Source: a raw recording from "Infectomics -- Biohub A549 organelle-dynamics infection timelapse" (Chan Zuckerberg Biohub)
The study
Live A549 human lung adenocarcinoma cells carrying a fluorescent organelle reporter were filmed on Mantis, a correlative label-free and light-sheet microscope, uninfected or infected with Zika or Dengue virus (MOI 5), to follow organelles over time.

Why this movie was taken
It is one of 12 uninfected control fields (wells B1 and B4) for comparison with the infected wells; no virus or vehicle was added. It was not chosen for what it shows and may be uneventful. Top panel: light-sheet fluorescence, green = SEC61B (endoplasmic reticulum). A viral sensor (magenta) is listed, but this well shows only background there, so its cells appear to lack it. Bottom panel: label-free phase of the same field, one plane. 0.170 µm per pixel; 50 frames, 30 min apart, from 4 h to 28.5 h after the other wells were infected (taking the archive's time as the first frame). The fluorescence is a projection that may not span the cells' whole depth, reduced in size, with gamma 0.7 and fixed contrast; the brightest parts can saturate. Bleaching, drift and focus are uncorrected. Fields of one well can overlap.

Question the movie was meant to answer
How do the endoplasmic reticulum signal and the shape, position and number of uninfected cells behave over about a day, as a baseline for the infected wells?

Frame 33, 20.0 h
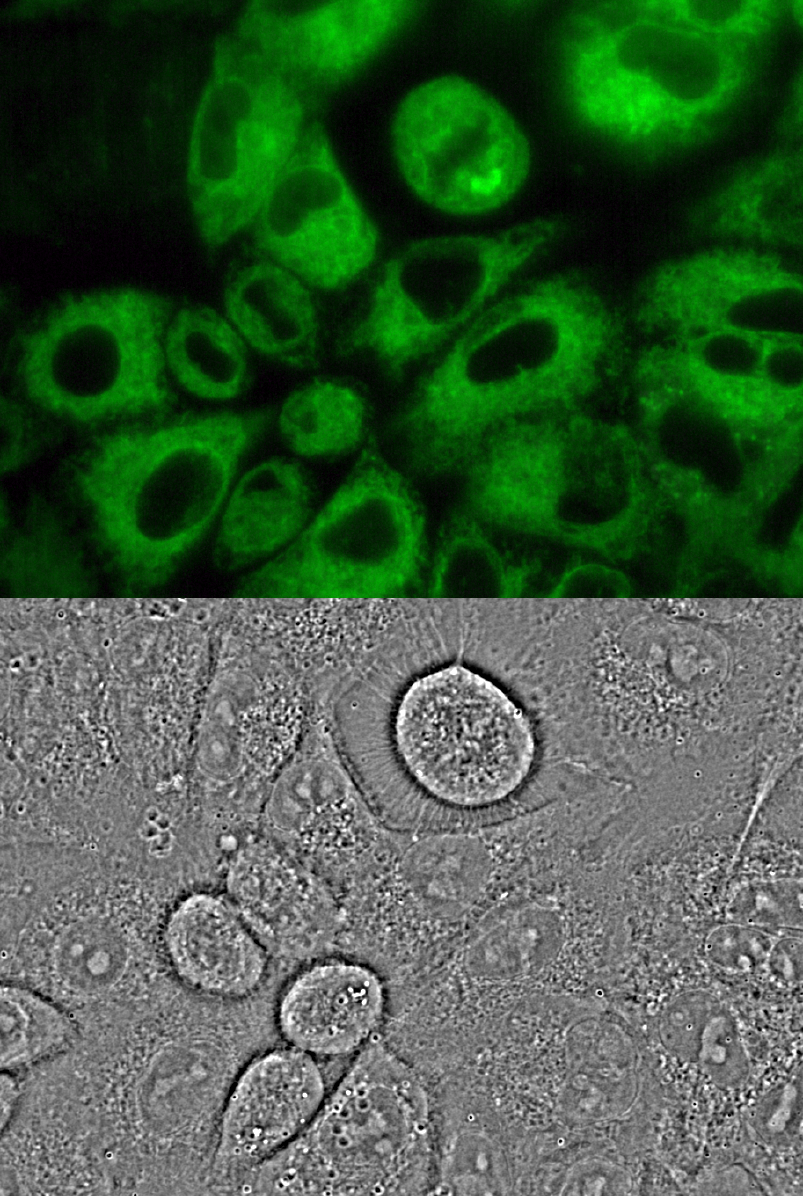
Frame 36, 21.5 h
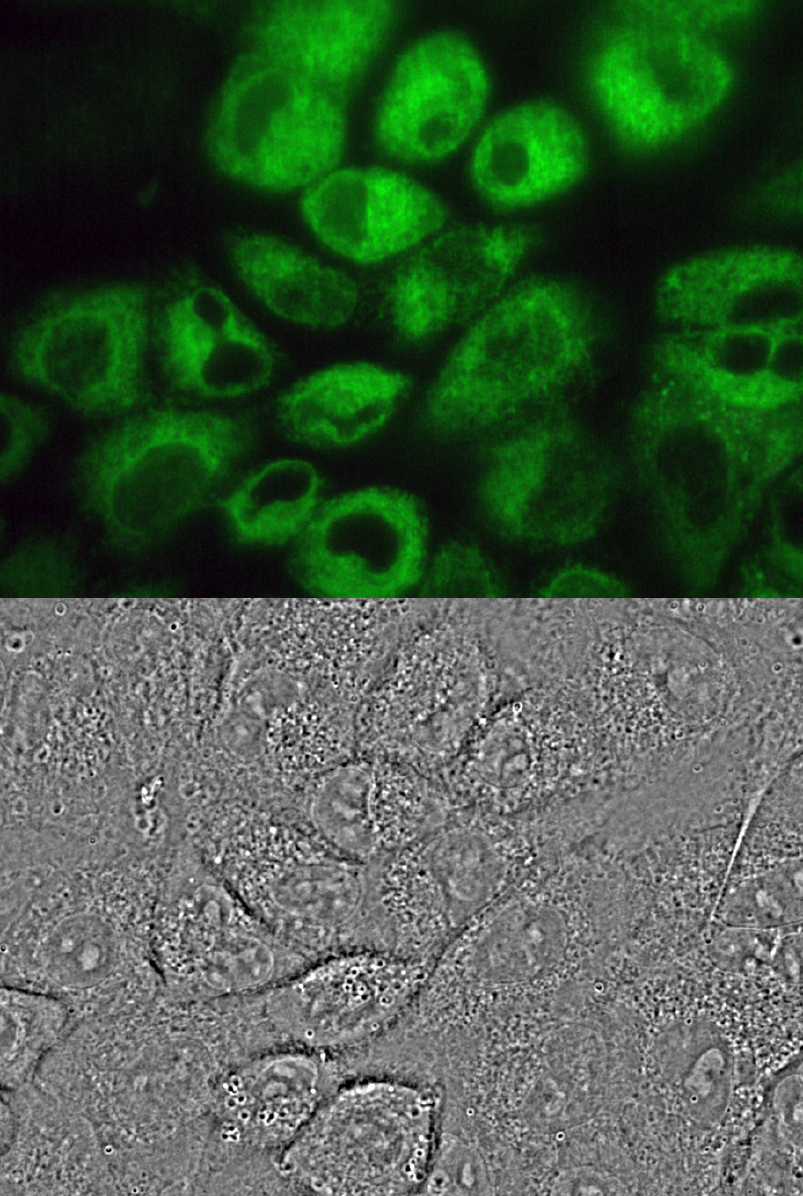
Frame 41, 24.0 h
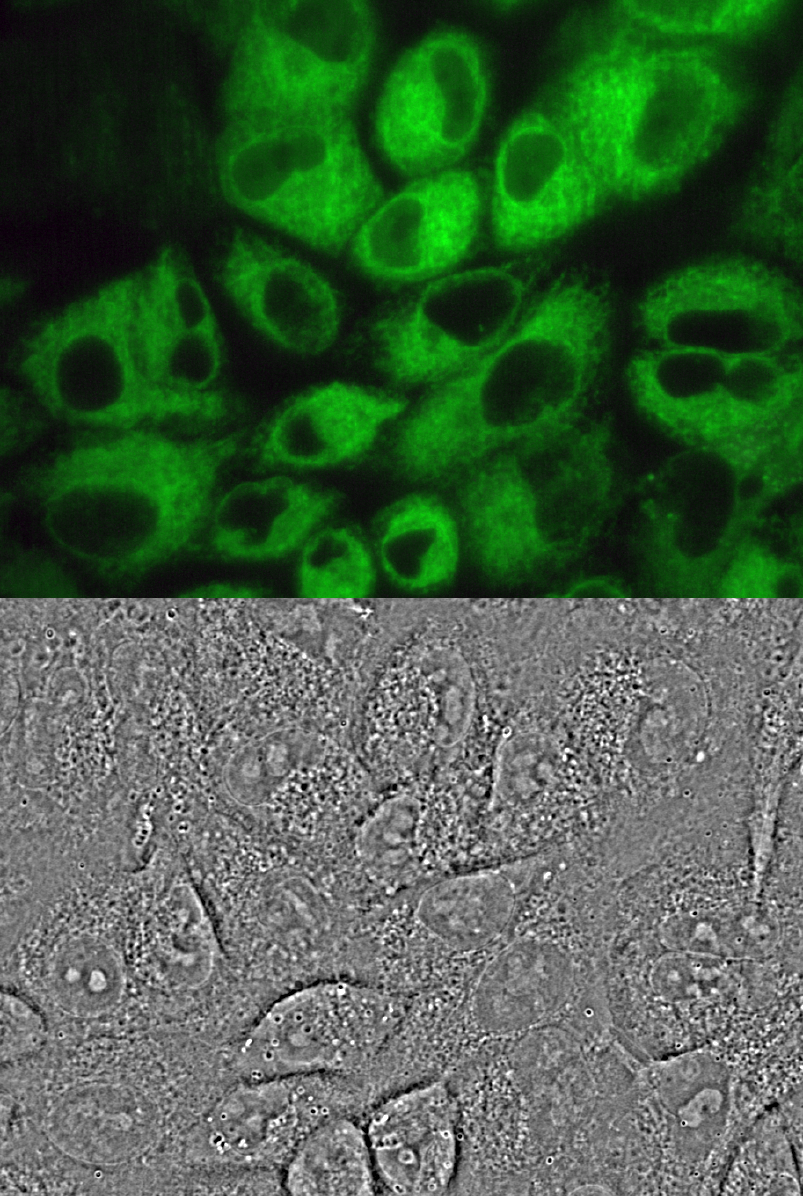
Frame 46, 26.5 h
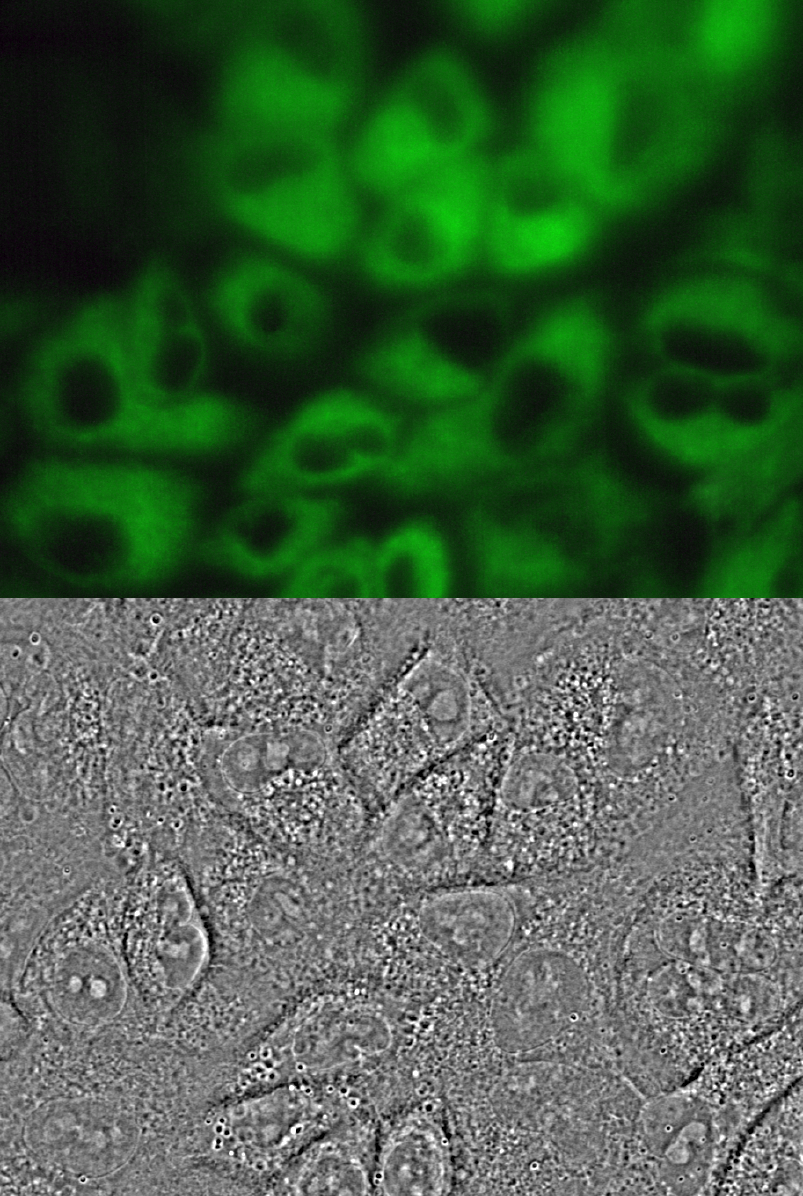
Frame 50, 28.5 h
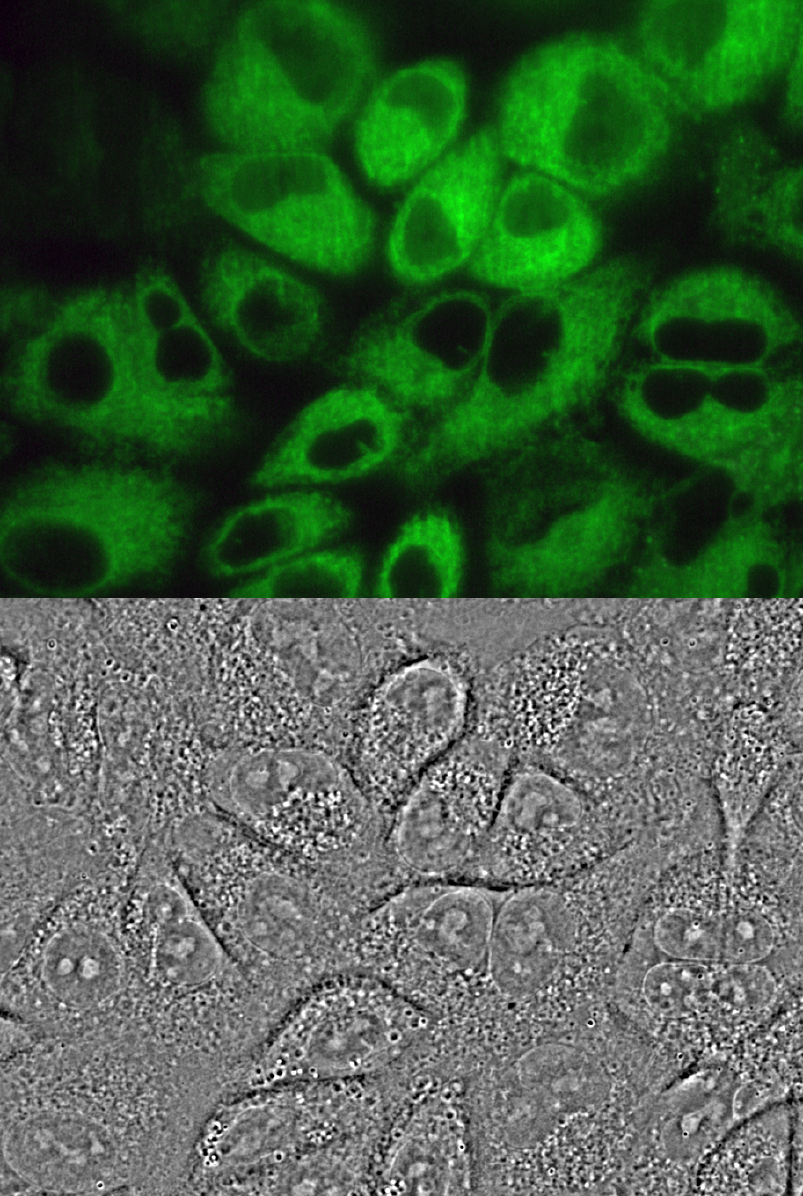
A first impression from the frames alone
A crumpled post-mitotic nuclear envelope may mature into a lasting ER spur inside the nucleus. At 21.5-22.5 h this daughter's nuclear rim is scalloped and beaded with SEC61B, unlike the smooth rims of other daughters. The folds look weaker by 24.0 h, but ER enters a deep notch at 26.0 h and a bent spur remains at 27.5 and 28.5 h. If this is one continuous structure, it links abnormal envelope expansion after mitosis to an interphase nuclear invagination. It is known from other work that nuclear envelope invaginations can form in interphase or after mitosis, but the sequence seldom comes with lineage. The continuity here is inferred, since the folds are not clear in every frame.

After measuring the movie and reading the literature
Folded nucleus after division, still notched hours later
In one uninfected lung cancer cell, a newly divided nucleus looked crumpled and had a notch about eight hours later, but whether it is the same fold could not be traced, and 5 of 9 other-looking, smoother newborn nuclei also gained notches.

What is missing comes first. Whether the early crumples and the late spur are one structure cannot be traced here, because the section misses the site at 23.5-25.0 h; and a count over 14 daughters does not establish that early folding predicts late notches.

When a human cell divides, its nuclear envelope is taken apart and rebuilt around each daughter's chromosomes. The first reader proposed that one daughter rebuilt a crumpled envelope and that a crumple matured into a lasting inward spur of ER.

In that one cell, the start and the end are seen. A rounded mother at 19.5 h gives two daughters at 20.0 h. The upper daughter's nucleus is lobed by 21.0 h and its rim folded at 21.5-22.5 h. A notch about 2-3 um deep lies on the lower side at 7 of 7 frames from 25.5 to 28.5 h, and in phase from 26.5 h.

The contrast with other cells fails. The sister, smooth at 20.5-21.5 h, had spurs at 24.0-25.5 h that were mostly gone by 28 h. Early folding is frequent in daughters in the main movie and in 3 of 4 other control movies. By contour, 5 of 5 early-rough and 5 of 9 early-smooth daughters had a late notch (two-sided p 0.22). Other thresholds gave p of 0.095 to 1. The sample is small, unblinded and from well B1, so modest inheritance is not excluded.

Position is equivocal. The nearest early fold lies 0.02, 0.15 and then 0.31 of the half-length from the late notch over three frames, and random folds would match within 0.15 in 30-42% of cases.

Projection and focus could produce part of this. ER signal dips together in 5 of 5 fields at 21.5-23.5 h and at two earlier times, which I infer to be shifts of the imaged plane; the crumpled view comes from such an episode. A lobed nucleus cut at different heights could look crumpled, then smooth, then notched. Noise is unlikely, since the notch is in two modalities.

There is no source paper and the record is silent. The nearest opened paper, PMC9243388, cites the proposal that channels remain from incompletely resolved invaginations after mitosis, and says that they also arise in interphase, as does PMC5547041. Post-mitotic folding has been filmed under progerin (PMC13327547), and wrinkling follows nuclear rounding (PMC13650492). What is left as new is one lineage without proven identity.

This is best read as ordinary A549 nuclear folding. Envelope expansion and any mechanism are untested. A full-depth series at 5 min with a lamin marker, scored blind, would decide it.

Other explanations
1. One early fold persists as the spur (about 35%; a special case of the best explanation). For: frame 36 and 37 folds at +0.39 and +0.52 near the late mean +0.37, and a notch bounding a right lobe probably at frame 39. Against: frame 38's nearest fold is at +0.68, mismatch grows 0.02, 0.15, 0.31; chance match 30-42%; site unseen at 40-43.
2. Early folds resolve and a new interphase invagination forms (about 35%). For: the early-smooth sister had spurs at 41-44 and lost most by 49. Against: roughly similar position in the focal nucleus.
3. A change of optical section through a permanently lobed nucleus explains most of it (about 30% as the whole story; likely contributes). For: common dips at 36-40 in 5 of 5 fields. Against: notch in all of 44-50 and in phase.
4. Abnormal envelope expansion after mitosis as cause: untested; under 10%.
5. Noise or compression: excluded, being in consecutive frames and two modalities.

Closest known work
Nearest: PMC9243388 (opened at passages), a review stating Fricker et al. 1997's hypothesis that intranuclear channels result from incompletely resolved invaginations during envelope reassembly at the end of mitosis, and that channels also form in interphase. Same: the proposed link and its rival. Differs: a review, no A549 lineage. Left as new: one A549 lineage seen at 30 min, with identity of the fold unproven.
PMC5547041 (opened at passages): nucleoplasmic reticulum can form in interphase without mitosis. Differs: fibroblasts, molecular labelling.
PMC13327547 (opened at passages): 30-min time-lapse of U2OS; under progerin, folded and lobulated nuclei appear only after mitosis. Differs: progerin-driven; here untreated A549.
PMC13650492 (opened at passages): nuclear wrinkles arise with nuclear rounding and density in MCF10A and on trypsin rounding in several lines. Differs: no post-mitotic lineage in the passages read.
PMC13761373 (abstract opening only): blebs typically form within 12 h of mitotic exit, some long-lived. Differs: outward blebs.
I found no report of this exact A549 SEC61B sequence.

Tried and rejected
A field-wide automatic notch count was rejected: its overlay takes many intercellular gaps for nuclei, so its percentages are not used. The first threshold segmentation of the focal nucleus leaked at frames 35, 36, 38, 40 and 42; replaced by an ellipse-limited one, which still leaked on the left at 36-39, so only lower-side folds away from the leak are used. In a check the focal frame 45 (0.6 um) missed the right lobe, P1 frame 8 and U-L frame 47 failed. A sweep of notch thresholds and exclusions gave no significant link between early and late folding. Not run: nuclear growth curve (area changes with the section), blind scoring, full-depth tracing (only a projection is available).

